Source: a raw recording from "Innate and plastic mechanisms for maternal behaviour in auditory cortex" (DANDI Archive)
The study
Virgin female mice can learn to retrieve isolated pups while co-housed with a mother and litter. The authors imaged calcium in excitatory or inhibitory neurons of the auditory cortex of female mice while playing pure tones, recorded pup calls, and calls morphed to be faster or slower, to ask how much of the cortex's sensitivity to pup calls is innate and how experience and oxytocin shape it.

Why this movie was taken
It is one of the recordings with simple sounds, here trains of 32 kHz tones at several repetition rates. Sound times are not stored. The session name contains 150, 550, 350, 850 and 50, possibly train timings, but this is not explained. Mouse NV140 (C57BL/6), experience with pups not described. In vivo two-photon imaging of excitatory neurons; the calcium indicator is not named; a cell brightens as calcium rises with firing. One grey panel, 232 frames about 0.26 s apart, 0 to 59.14 s, cut from raw frames 1180-1413 of 2020. Running mean of 3 frames (0.8 s), slight smoothing, fixed contrast; no motion or bleaching correction, so shifts of tissue or focus can also change brightness. Scale not recorded; the picture may be rotated or mirrored. Not chosen for its content; it may be uneventful.

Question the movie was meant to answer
Do excitatory neurons in the auditory cortex change their calcium signal during tone trains of different repetition rates, and if so which cells and when?

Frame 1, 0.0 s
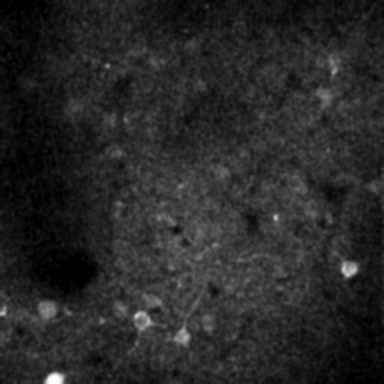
Excitatory neurons of the auditory cortex receive sound information from the thalamus and from one another. When they fire, calcium enters through voltage-gated channels and the indicator brightens, decaying over hundreds of milliseconds or longer, so a cell's brightness gives a slow, blurred trace of its spiking. The experiment probes whether these cells follow the repetition rate of 32 kHz tone trains. Rate matters because mouse pup distress calls come as rhythmic syllables, known from other work to repeat several times a second, and tones isolate that timing from the calls' more complex structure.

Here only a sparse set of somata stands out from a dim, grainy neuropil of dendrites and axons. One neuron shows a bright cytoplasmic rim around a darker nucleus, the usual pattern for a nucleus-excluded indicator in a healthy cell, and sends out two thin processes. Its neighbour has a tapered soma and a long process, probably a pyramidal cell's apical dendrite. A few others are more evenly filled, and the brightest, at the tissue edge of the field, could be strongly expressing, unhealthy or active; one frame cannot separate these. The large dark region is probably a blood vessel or its shadow. This frame sets the baseline, with no response yet demonstrable.

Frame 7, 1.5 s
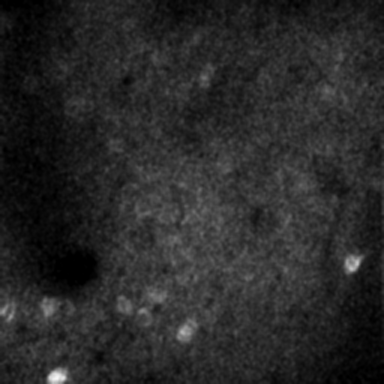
Calcium falls in two excitatory neurons that were bright when the movie opened, probably just after firing. The rim-bearing neuron and its two processes begin to dim at about 0.8 s and the cell loses over a third of its brightness by 1.5 s; its tapered neighbour and that cell's probable apical dendrite dim from about the same time. The fall starts while the somata and capillary-like gaps are still in place, so soma and dendrites fading together fits calcium being cleared from cells that had just been active.

Two neighbouring puncta fit brief local activity for the same reason: the second appears at 0.5 s as the first persists, and both are gone by 1.3 s, with the tissue barely moving for most of that time. They could be boutons or stretches of dendrite.

Only after 1.0 s does the brain shift, probably because the mouse moved. The somata slide together, and by 1.5 s frame averaging smears thin processes and cell outlines. That movement hides the end of the decay, so the loss of fine dendrites at 1.5 s is partly blur, and some change of depth is possible too. Without sound times, the earlier firing cannot be tied to a tone.

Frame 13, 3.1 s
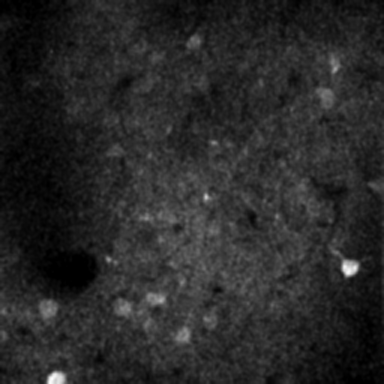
The cortex slides sideways and comes most of the way back, probably with a body movement, and once it settles several neurons and neurites show calcium activity. The displacement is greatest at about 1.8 to 2.0 s, roughly half a soma across. Most blurring then can come from averaging moving tissue, so brightness changes in the somata low in the field cannot be trusted. A brief change of depth is also possible.

By 3.1 s the capillary-like gaps are nearly back in their earlier form, so what differs now is mainly activity. The bright neuron across the field gains about half in brightness by 2.6 s and shows a thin process by 3.1 s. Soma and process brightening together fit a calcium rise spreading into a dendrite, though the rise began during the movement and part of it may be refocusing. A central punctum doubles in brightness between 2.6 and 3.1 s, and the two-lobed soma low in the field begins to brighten. Different cells therefore become active within a second of the movement; movement-related input, a sound or chance could each explain that timing.

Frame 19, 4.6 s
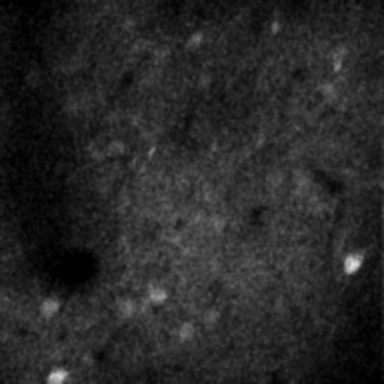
Individual neurons and neurites become active in turn while the cortex rests until about 4.1 s, then the brain moves again. During the pause the capillary-like gaps stay in place, so brightness mostly reports calcium. The central punctum peaks at 3.3 s and falls over the next second. A thin, kinked neurite lights at 3.3 s and fades by 4.4 s. The two-lobed soma low in the field reaches its peak near 3.6 s, clearly brighter than at 2.6 s. A small cell body at the far edge more than doubles in brightness between 3.3 and 4.1 s. Fast rises followed by falls over about a second suit brief firing or local dendritic calcium.

The tapered neuron meanwhile goes on dimming slowly, as expected of calcium decay after its earlier activity.

The sideways shift after 4.1 s stretches somata and short neurites along one direction, so the streaks at 4.6 s are averaging of moving tissue and not true cell shape. The active sites do not rise together, and their staggered timing gives no clear shared tone response.

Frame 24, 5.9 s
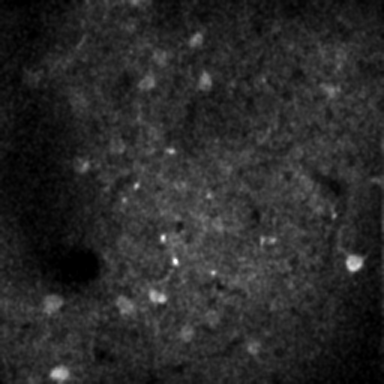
Several neurons and neurites turn on while the displaced cortex comes nearly to rest. After the shift of 4.4 to 4.9 s the same somata and capillary-like gaps reappear a fraction of a soma to one side, so the tissue has mainly slid within the plane and the new bright structures are probably newly active ones.

Two somata high in the field nearly double in brightness together between 4.9 and 5.9 s, which suggests a shared drive. The two-lobed soma low in the field stays bright, and a central punctum has a second transient that peaks near 5.4 s. Two further puncta brighten in step to 5.9 s, and the lower one gains a thin process heading toward the two-lobed soma. A neurite filling with calcium along its length would do this; whether it belongs to that soma is not shown.

The small body at the far edge and the kinked neurite fade over the same period, as earlier activity decays. These overlapping rises make the busiest second so far. They begin during or just after a movement of the brain, so arousal or body movement is as likely a cause as a tone.

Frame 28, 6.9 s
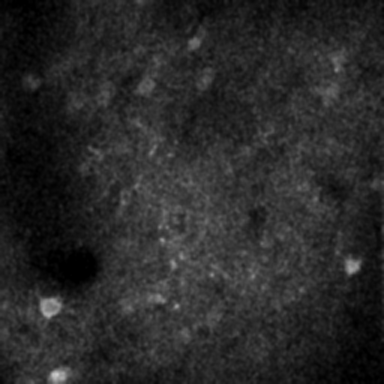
The neurite with two bright puncta finishes its calcium transient and the neuron beside the dark region begins one. Until about 6.1 s the cortex is still, and the process from the lower punctum nearly reaches the two-lobed soma. From 6.4 s puncta, process and soma dim together. That is consistent with calcium falling in one connected cell, although the neighbouring somata high in the field fade as well and the tissue starts to slide back at this time, which blurs fine processes.

The streaks in the upper puncta after 6.4 s follow the direction of that slide, so they are probably smeared points and not new neurites. The bright neuron across the field loses about 30% of its brightness between 5.9 and 6.9 s and its fine processes go with it, as expected from decay.

The soma beside the dark region does the opposite. It brightens between 6.7 and 6.9 s into a rim around a dimmer nucleus, the cytoplasmic pattern of a nucleus-excluded indicator as calcium climbs. Its size hardly changes, so the onset of firing is the likeliest reading, although movement is still too strong here to be certain.

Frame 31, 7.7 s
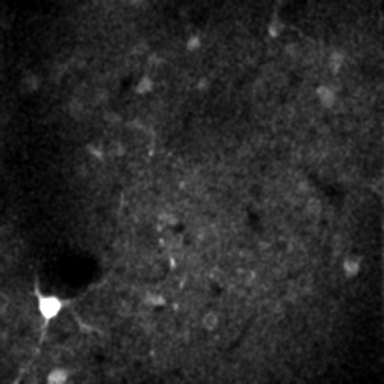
The neuron beside the dark region fires a strong burst, the clearest calcium event so far. Its soma more than doubles in brightness within about half a second and reaches the display limit by 7.7 s. The rim brightens first and the darker nucleus is then lost in the glare. Its dendrites appear over the same frames, one of them branching, as back-propagating spikes probably bring calcium into the whole proximal tree.

By 7.2 s the cortex has almost stopped sliding, the vessel and the capillary-like gaps have their usual outlines, and other somata keep their size. A change of plane would have altered these too, so the dendrites become visible mainly because they fill with calcium. Other cells help to rule out a general rise: the soma at the tissue edge hardly changes and the one across the field goes on dimming.

A few other structures join in. The small body at the far edge brightens again, and thin neurites become clear high in the field. The burst comes as a body movement ends, so movement-related drive, a tone and spontaneous firing all remain possible without sound times.

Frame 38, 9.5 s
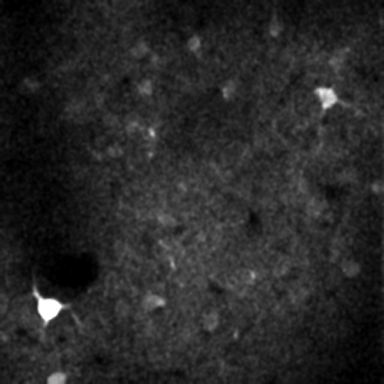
A second excitatory neuron fires while the first is still full of calcium. The cell high on the far side is dim and rounded until 8.7 s, then climbs quickly to a peak at about 9.5 s, when it is roughly twice as bright. Its corners sharpen and a dendrite becomes visible by 9.2 s, with a fainter one below. The cortex has nearly settled and the capillary-like gaps are unchanged, so the cell looks angular mainly because its dendrite bases have filled with calcium.

The neuron beside the dark region stays at the display limit, which hides any fall in its soma, but its long lower dendrite and its side branches fade after 8.7 s. Thin dendrites can clear calcium faster than the soma because of their large surface for their volume, so this looks like recovery after the burst more than continued strong firing.

Other sites are briefly active: a branched neurite high in the field peaks between 8.2 and 9.0 s and then fades, and a small body in the middle of the field flares at about 9.0 s. The two main neurons start nearly two seconds apart, so they do not share one response.

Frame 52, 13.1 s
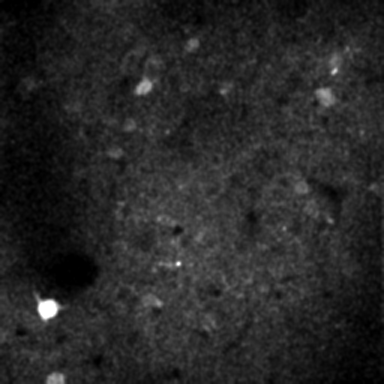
A third excitatory neuron becomes active as the earlier two recover. This cell, high in the field, is a dim blur until 10.0 s; by 10.8 s it shows a bright rim around a darker nucleus and a process, probably a dendrite. By 11.8 s the soma is fuller and the process is fading, the order expected when a thin dendrite clears calcium before the cell body. The soma is still brighter by 13.1 s, so it probably fires more than once.

The angular neuron on the far side loses its dendrite between 10.0 and 10.8 s and dims smoothly, its brightness above rest falling by about two thirds in the first 2.6 s, as calcium decays. The neuron beside the dark region also loses its dendrites, though its soma stays at the display limit and its own decay is hidden. The vessel and capillary-like gaps hold their shape throughout, so these cells are changing within a steady plane.

Puncta take turns: a central cluster peaks at 10.8 s, then a short neurite below it and another high on the far side brighten by 13.1 s. Each lasts one to two seconds, like brief activity in dendrites or axons. No shared tone response emerges.

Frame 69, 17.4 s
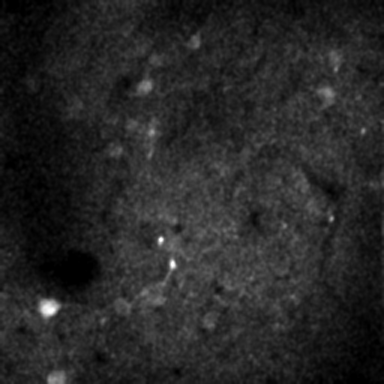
Calcium activity passes from one structure to the next in a steady plane, and ends in the bending neurite that was active near 6 s. The soma high in the field peaks at about 14 s, nearly five times its resting brightness, and then decays. Just below it a neurite brightens from 14.1 s, peaks near 15.1 s and fades to a thin process by 17.4 s.

The neuron beside the dark region falls below the display limit at about 16.5 s and its upper process fades. Its outline and the vessel's are otherwise unchanged, so the dimming is probably the late part of the decay from its burst. The clipped display cannot show whether it also fired again in between.

The two puncta of the bending neurite begin to rise at 16.6 to 16.9 s and are bright by 17.4 s, the lower one with a thin process running toward a cluster of faint somata. The brain gives a small jolt at 17.2 to 17.7 s, but the rise has already begun, so calcium entry into this neurite explains it best. Whatever drove it may also have led to the movement, or the timing may be chance. These staggered events reveal no shared tone response.

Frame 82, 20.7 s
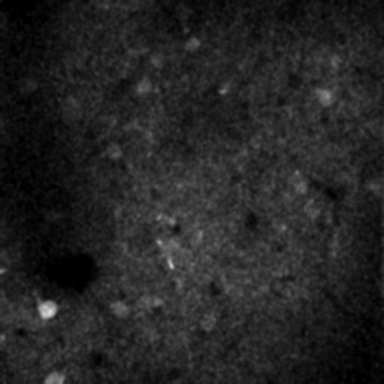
The bending neurite carries a large calcium transient along its length, then recovers. Its two puncta rise and fall together, near their peak from 17.7 to 18.7 s, good evidence that they are thicker points, or varicosities, of one neurite. The thin lower process is brightest at 18.2 s and has mostly gone by 19.2 s, while the link between the puncta lasts past 20 s. The tissue is nearly still by then, so the earlier loss of the thin process probably reflects quicker calcium clearance there, or a weaker signal to begin with.

The lower process runs past the two-lobed soma to the rounder soma beside it. That rounder soma begins to brighten at about 17.5 s, roughly half a second after the puncta, more than doubles by 18.4 s and stays up until about 20 s. It could be the parent cell or a partner driven at the same time; the later start argues against simple spread from it.

A beaded neurite higher up fades after 18.4 s, and a distant punctum flares near 18.4 s with the bending neurite. The neuron beside the dark region continues its slow decay. Several structures rise within about a second here, but they are few.

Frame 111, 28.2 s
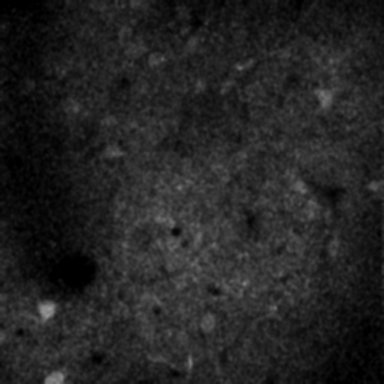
This stretch of cortex goes quiet. The bending neurite fades until it is gone by about 24 s, and the soma high in the field and the pair low in the field return to rest. The diffuse neuropil glow, which pools activity of many fine dendrites and axons, sinks to its lowest level so far by about 28.5 s. The neuron beside the dark region decays over many seconds, slower than other cells, as expected after a very large calcium load or if it keeps firing a little.

The capillary-like gaps and the vessel keep their outlines, so the plane is stable and the dimming of somata and neurites is mainly calcium decay. Resting cells show faint rims around darker nuclei.

A few brief events interrupt the quiet. A short oblique neurite lights at about 22 s, with another punctum at the same time. One isolated punctum near the edge of the bright neuropil peaks at 23.8 s, a pair of puncta peaks at about 25 s, and a small cluster follows at 26.9 s. Most last one to two seconds and stay local, as expected of separate axons or dendrites. Sparse firing with no shared onset gives no sign of a tone response.

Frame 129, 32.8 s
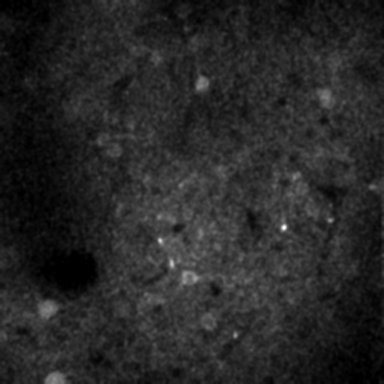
Activity returns after the quiet, first in neurites and then in somata. Nothing stands out until about 29.7 s. Two puncta light at 30.2 to 30.7 s and fade within about a second. The two puncta of the bending neurite follow, peaking near 31.5 s with a thin tail, at roughly half the size of their transient at 18 s. The two pairs lie in a line but peak most of a second apart and decay separately, too slow for one spike travelling along a dendrite. They are more likely two neurites, or two separately driven parts of one, active in turn.

A soma beside the tail brightens from 30.5 s into a clear rim around its nucleus, and stays bright to 32.8 s. No continuous link joins it to the neurite. A thin horizontal process across the field flashes at about 31 to 31.7 s.

A soma high in the field rises abruptly at 32.5 s and by 32.8 s is round and bright with a short process, as firing fills its cell body and a dendrite base; a distant punctum lights with it. The vessel and capillary-like gaps do not change, so this is activity in a steady plane. The neuropil glow rises modestly too, but the events spread over two seconds and show no single shared onset.

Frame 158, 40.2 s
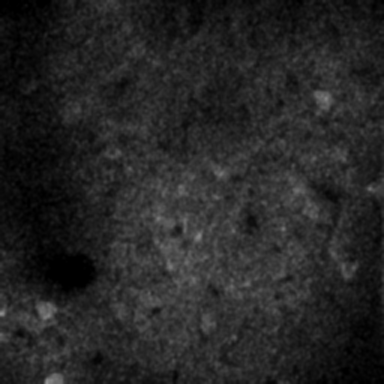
Neurons and neurites recover from the last events, then a group of puncta fires together. The bending neurite fades by about 34 s and the rim-bearing soma beside it by 35.3 s. The soma high in the field peaks at about 33.5 s, has lost about half its rise by 34.6 s and then decays slowly; thin branched neurites elsewhere flash near 33.5 s and go.

At 37.4 to 37.6 s three puncta near the capillary-like gap light up almost in the same frame. They reach three to four times their resting brightness by 38.4 s and are mostly gone by 39.4 s. Such near-perfect unison suggests branches of one axon or dendrite, although separate cells sharing an input could do it. An isolated punctum further across the field and the rounded soma low in the field brighten with them. This is the most coordinated change so far, and the dark gaps keep their shape through it, so it is calcium. One more punctum, just below the group, peaks a second later.

At 39.9 s the neuron across the field, dim since about 20 s, begins to brighten, with a V-shaped edge and dendrite base showing by 40.2 s. A shared input is possible for the puncta; no sound time is available to test it.

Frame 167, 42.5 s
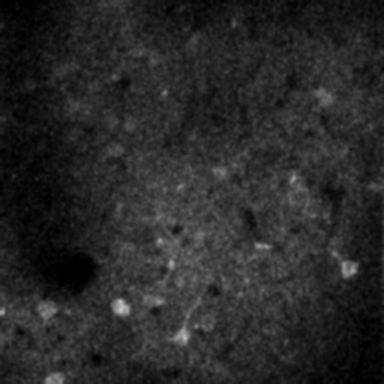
Several excitatory neurons fire within half a second of one another, a strong candidate for a shared response. Between 42.0 and 42.5 s the rounded soma low in the field more than doubles in brightness. Its tapered neighbour doubles, with its long process, probably an apical dendrite, lighting too. A short neurite elsewhere brightens by more than half, and the neuron across the field starts a second, larger rise. The neuropil glow rises with them by a few percent.

The somata shift by less than a tenth of their width and the capillary-like gaps keep their outlines, so the plane is the same before and after. The tapered neuron and its dendrite look as they did in the opening frame because the same cell is probably active again, while the rim-bearing neuron that was bright then is silent now.

Before this, activity is modest. The neuron across the field makes a small transient that peaks at about 40.7 s and falls by 41.5 s. Two puncta near the gap and one farther away brighten by 41.0 s. The angular neuron high on the far side takes no part, so only some cells join the later event. A tone, a small body movement or recurrent excitation could each drive it.

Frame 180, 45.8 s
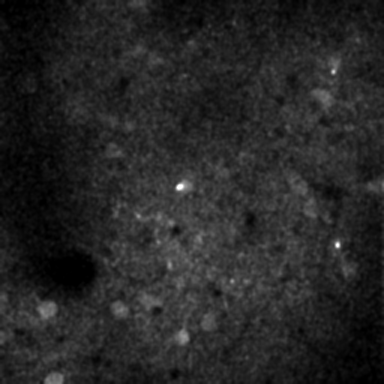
The group of neurons that fired at about 42 s peaks and decays, with one central site joining late. The rounded soma peaks at 42.8 s, falls for half a second, then holds about twice its resting level until after 44 s. The tapered neuron peaks at 43.0 s, dips, and rises again to 44.3 s while its apical dendrite shortens and returns, which looks like a second burst in the same cell. It then dims and the dendrite fades, leaving a rounder soma by 45.8 s. The neuron across the field peaks at 43.0 s and returns most of the way by 45.8 s. The vessel and gaps do not change shape, so these rises and falls are calcium.

The strongest change is a central punctum, which jumps between 42.8 and 43.0 s, reaches the display limit by 43.5 s and stays high. It gains a dim, soma-like glow on one side, and thin processes appear around it at 43.5 s, so it may be the thick base of a dendrite or a small cell body filling with calcium.

Two other puncta on the far side brighten by 45.3 s, too late to belong to the same onset. The cluster at 42 to 43 s is therefore a group of co-active cells with a tail of separate activity.

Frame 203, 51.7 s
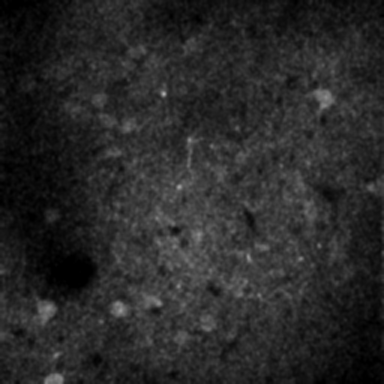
The central site recovers, the network quietens, and then many neurons and neurites begin to turn on almost together. The central punctum loses its soma-like glow and decays over several seconds, reaching about a quarter of its rise by 49 s, without moving sideways, as calcium clears. Single puncta fire in between: one on the far side at 48.1 s, one near the vessel at 48.9 s, and one below the capillary-like gap at 49.7 s. The neuropil glow then falls to a trough at 50.4 s.

From about 51.2 s the field wakes. The rounded soma low in the field leads, and from 51.5 s a thin, branching neurite, the angular neuron high on the far side, and several separate puncta start to rise within one or two frames. The neuropil glow is up by about a sixth at 51.7 s. Only a nudge of the tissue, smaller than a tenth of a soma, comes just before, and the gaps and vessel keep their outlines, so the rise is activity.

This many sites starting at once is more than their separate timing would give by chance. A shared drive is likely; a tone train could supply it, but arousal or a small body movement could as well. Sound times are needed to tell.

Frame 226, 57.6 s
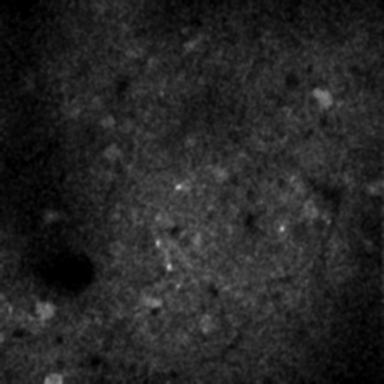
The shared activation peaks and decays, and the bending neurite then fires again. The branching neurite reaches about five times its resting brightness at 52.2 s, together with the angular neuron high on the far side and another soma high in the field. The neurite and that soma decay with time constants near 2 to 3 s, and the neuropil glow, which peaks at 52.0 s, falls back within a second. The rounded soma peaks slightly earlier. This is a brief, coordinated burst.

The two bending-neurite puncta start to rise at 53.5 s and stay near their peak from 54.2 to 55.6 s; the lower one's process runs toward the two-lobed soma, then fades first while the link between the puncta persists. The same order occurred at 18 s, so the thin process again loses its signal sooner. The gaps stay fixed, so the plane has not moved along the neurite.

The central punctum peaks near 55.3 s and a far-side punctum near 55.8 s. The two-lobed soma brightens by about a third with the neurite, while the rounder soma beside it rises less and earlier. That slightly favours the two-lobed cell as partner this time. All dim by 57.6 s. The separate peaks are spread over two seconds, so this looks like linked but not simultaneous activity.

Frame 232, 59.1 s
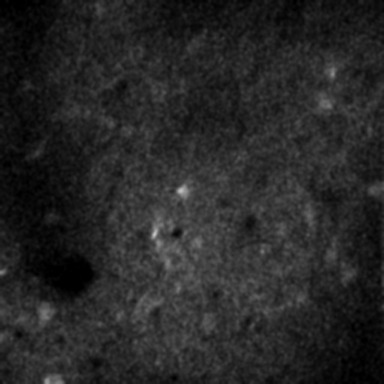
Two neurons low in the field fire together before the brain moves at the very end. From 57.9 s the tapered neuron and the rounded soma brighten, peak at 58.4 s at about 1.6 to 1.7 times their level at 57.6 s, and dim by 58.9 s. These are the same two cells that rose together at 42 s, and the tissue is still at this moment, so this is a real paired transient, smaller and shorter than before. Repeated co-activation suggests that they share inputs or excite one another.

The bending neurite's puncta continue to fade, with their link lost by 58.4 s, and the far-side punctum goes too.

After 58.6 s the cortex slides again, by a fraction of a soma, probably with another body movement. A short neurite then lights beside the capillary-like gap, the angular neuron dims and a spot appears above it, while the central punctum broadens into an angular body. Movement blurs outlines and may shift depth here, so these last changes cannot be read as firing with confidence, though calcium may contribute to the neurite's brightening. Without sound times, nothing here can be assigned to a tone.

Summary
Excitatory neurons and neurites in this patch of auditory cortex fire sparsely, mostly one after another; calcium often fills soma and dendrites together, then fades over a few seconds. From about 7.5 to 58.5 s the vessel and capillary-like gaps keep their outlines and the somata shift little, apart from a small jolt at 17 s, so most brightening there is calcium. Movement hides much only in parts of the first 7 s and in the last half second.

The neuron beside the vessel fired a burst at 7 to 7.7 s, its dendrites lighting with it. Its soma stayed at the display limit until about 16.5 s and then decayed. Other neurons followed at 9.5 s (the angular cell) and from 10 to 14 s (the soma high in the field). The bending neurite was active near 6, 17 to 20, 31.5 and 54 to 56 s. After a quiet spell near 28 s, three puncta fired in unison at 38 s, several neurons fired together at 42 to 43 s, and the largest shared rise came at 51.5 to 52 s.

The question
Yes, these neurons and neurites change their calcium signal, often several-fold, but the movie does not show that tones cause it or that repetition rates are told apart, because sound times are missing. The best candidate for a shared response is 51.5 to 52 s: a branching neurite, the angular neuron, two further somata and several puncta rise within about a second, more sites than chance would give, and the neuropil glow rises by about a fifth from its trough. The group at 42 to 43 s is a weaker second, since so few sites may coincide by chance. No regular interval between events stands out. In mouse auditory cortex, repeats of the same sound recruit differing ensembles (PMC12685297), so a tone response need not repeat the same cells.

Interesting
First, the rounded and tapered somata rise together at 42 s and, more weakly, at 58 s. They also rise together in another recording from this mouse, made with pure tones, so they probably belong to one small ensemble; moderate confidence. Longer recordings with sound times, or exciting one cell while imaging the other, would separate shared input from direct connection.

Second, the bending neurite's two puncta rise and fall almost identically, but no soma follows them every time: the rounder soma joins at 18 s and the two-lobed soma at 55 s. In layer 5 cells of visual cortex, almost all distal dendrite events also appear nearer the soma (PMC6974354), so the neurite may belong to a cell outside the plane, or may be an axon; low confidence. Tracing it through a z-stack, then imaging neurite and soma together, would test this.

Third, the vessel neuron's burst at 7 s came as a body movement ended, and a very slight nudge of the tissue preceded the shared rise at 51.5 s, yet the bending neurite began to rise just before the jolt at 17 s. Movement may drive some events, or arousal may drive both; low confidence. Body video, pupil tracking and sound times together would test it.

